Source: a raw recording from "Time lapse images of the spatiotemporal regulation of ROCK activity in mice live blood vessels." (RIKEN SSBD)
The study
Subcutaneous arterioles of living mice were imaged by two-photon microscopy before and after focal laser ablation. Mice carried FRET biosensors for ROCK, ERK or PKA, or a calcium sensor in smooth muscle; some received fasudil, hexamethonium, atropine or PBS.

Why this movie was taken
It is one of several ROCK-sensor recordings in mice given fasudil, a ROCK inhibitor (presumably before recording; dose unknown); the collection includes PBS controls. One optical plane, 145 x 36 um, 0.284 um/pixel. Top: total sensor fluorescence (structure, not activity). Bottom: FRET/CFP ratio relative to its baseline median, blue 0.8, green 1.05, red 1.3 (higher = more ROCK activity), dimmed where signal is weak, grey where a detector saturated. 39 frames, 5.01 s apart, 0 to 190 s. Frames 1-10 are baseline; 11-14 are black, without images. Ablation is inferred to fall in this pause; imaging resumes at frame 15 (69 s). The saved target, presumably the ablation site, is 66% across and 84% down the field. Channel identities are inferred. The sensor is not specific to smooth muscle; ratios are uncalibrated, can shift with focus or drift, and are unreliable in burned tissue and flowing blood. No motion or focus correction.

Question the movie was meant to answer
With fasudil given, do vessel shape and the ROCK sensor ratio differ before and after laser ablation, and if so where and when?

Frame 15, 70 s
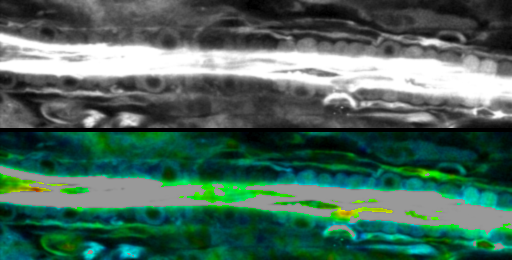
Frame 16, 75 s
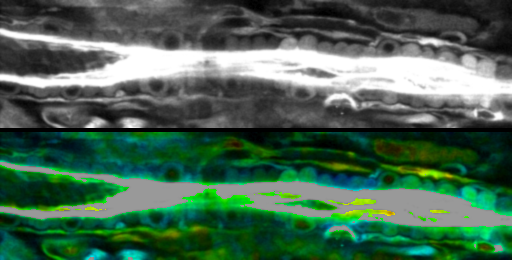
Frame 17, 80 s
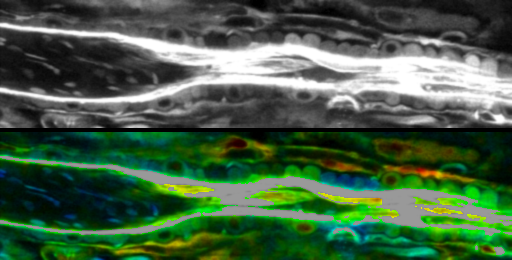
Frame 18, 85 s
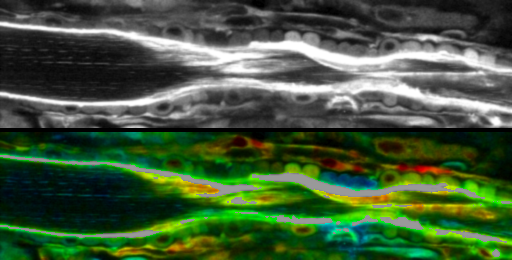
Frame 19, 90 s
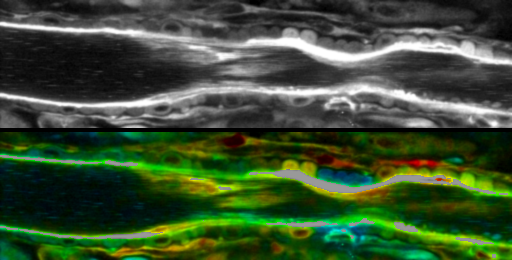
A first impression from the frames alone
ROCK sensor signal rises while muscle is losing force. Frames: muscle ratio is at or slightly below baseline when the vessel is shut at 70 s, then climbs as it reopens and stays flat at its peak near the burn while diameter keeps increasing. Knowledge: ROCK should prolong force by inhibiting myosin phosphatase. Inference: either the signal is a delayed injury response uncoupled from force by fasudil or falling calcium, or ROCK is being activated by stretch on reopening. The far segment opens first yet rises least, which weakens stretch or restored flow as the only cause. The onset of constriction was not imaged, so an earlier ROCK pulse cannot be excluded.

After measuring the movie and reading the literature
ROCK sensor rises while cramped artery reopens
In one small artery of a mouse given a ROCK blocker, a sensor meant to report ROCK climbed in the wall while the artery relaxed after a laser burn, but cells outside the vessel brightened just as much, so the signal is not specific to muscle and its cause is untested.

Untested first: nothing here shows which kinase moved the sensor. A dead sensor, the PKA sensor and imaging of the onset would be needed, and none was available.

What is seen: when imaging resumes after the burn the arteriole is shut and its muscle cells stand out as rounded beads. Most wall bins are then at or below baseline (13 of 17 above, 12 of 17 below). As the vessel reopens the ratio climbs in all 17 bins on each wall. Beads just left of the burn go from 0.92 to 1.19 at 105 s and stay flat until about 115 s while diameter still grows by about 3 um. That plateau before full reopening is local: in 6 of 17 bins per wall diameter was under 95% at the peak. The far-left stretch opens first and rises least.

The first reader treated this as a muscle event. It is not specific: extravascular tissue rises in all 34 bins by a similar amount. Across movies extravascular tissue rises above 0.05 in 5 of 6, the reopening wall in 2 of 6, both fasudil. In fasudil 11c, where most of the vessel reopens fastest, the wall does not climb while outside tissue does. This argues against stretch or flow as a sufficient cause. No drug effect can be claimed from three fasudil, two PBS and one hexamethonium movie.

Several measurements weaken any stronger account. Outside cells do not reliably lead the muscle (9 of 16 bins above, 12 of 16 below, neither significant). Distance from the burn and reopening time are confounded, and the lower-wall gradient is not significant. Blood-cell streaks, which should be stable, rise from 0.90 to as much as 1.00, on few pixels. A field-wide or out-of-focus part of up to 0.1 therefore cannot be excluded; it could account for the far-left rise, but not for the 0.25 near the burn, where cells opposite the burn fall at the same time. Smoothing, colour coding and clipping at 1.3 limit precision but would not create the rise; there is no projection or time averaging.

The best account is a delayed injury response overlapping relaxation (inference, about 55%). Whether it is ROCK is open: the nearest paper opened, PMC11548655, reports calcium-driven ROCK activity in cultured fibroblasts and notes PKA cross-reaction of the earlier two-colour ROCK sensor. PKA would fit relaxation under a ROCK inhibitor, but the construct here is not named. What remains new is the timing against diameter in a living vessel and the shared rise outside it. The source paper was not found; the file name ties the movie to its Figure 2E.

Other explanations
1. Stretch or restored flow on reopening, about 10%. For: overlap in time. Against: extravascular cells rise equally; the first segment to open rises least; 11c reopens within about 20 s away from the burn with no wall rise after its first image.
2. True ROCK activation specific to muscle, uncoupled from force by fasudil, about 10%. For: designed sensor; force falls while ratio rises; both wall-positive movies are fasudil. Against: not muscle-specific; 1 of 3 fasudil movies lacks it; a rise under a ROCK inhibitor is unexpected if the dose works.
3. Acid, ischaemia or redox effects on the fluorophores, recovering with flow, about 12%. For: slightly low when shut, rises as flow returns. Against: overshoots baseline by up to 0.25 for more than a minute.
4. Focus, cell plane, mixed light or field-wide shift, about 13% as main cause. For: blood streaks shift by up to 0.1; the wall folds and the inner line saturates; mild dependence on brightness (0.04-0.06) at 95-115 s. Against: beads followed by eye; cells opposite the burn go the other way.

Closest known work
Nearest opened: PMC11548655 (passages read). Same: a ROCK sensor rises in non-muscle cells, with calcium; it states that the earlier two-colour ROCK sensor cross-reacted with PKA. Different: cultured fibroblasts, minutes, no injury or vessel. Left as new: the timing of a ROCK-sensor rise against diameter in a living burned arteriole, and its presence outside the wall.
PMC4188025 (passages read): FRET calcium in living mouse arterioles; calcium peaks near the fastest constriction. Different: spontaneous vasomotion, no ROCK sensor or burn.
PMC5112504 (abstract only): bladder stretch activates ERK through ATP in lining, not smooth muscle. Different organ, kinase, stimulus.
PMC7383902 (passages read): biosensor review; passages found do not describe this.

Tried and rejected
Uniform gain shift (rejected: opposite beads fall), but a smaller field-wide part is not excluded because blood streaks rise by up to 0.1. Extravascular cells leading muscle (not supported: p=0.25 and 0.14; a lead of 5-13 s in 4 of 5 right-hand upper bins does not generalise). Outward wave in muscle (upper wall p=0.12, lower p=0.051; above vessel p=0.012; below p=0.17). Stretch as general cause. Drug effect (too few movies, focus and closure differ). Display: ratios were recovered from colours after spatial smoothing, clipped at 1.3, so strong peaks are underestimated; the inner line is saturated and not measurable when shut. One plane was imaged, with no projection or time averaging; the 20 s gap removed the onset. The edge tracker jumped at x 420-440 and at the burn in closed frames, so widths there are approximate. PBS 200604 values are unreliable: the wall was about 0.04 up from its first image and the near extravascular value dropped 0.16 at once, a change of plane. PKA-sensor movies were not offered.

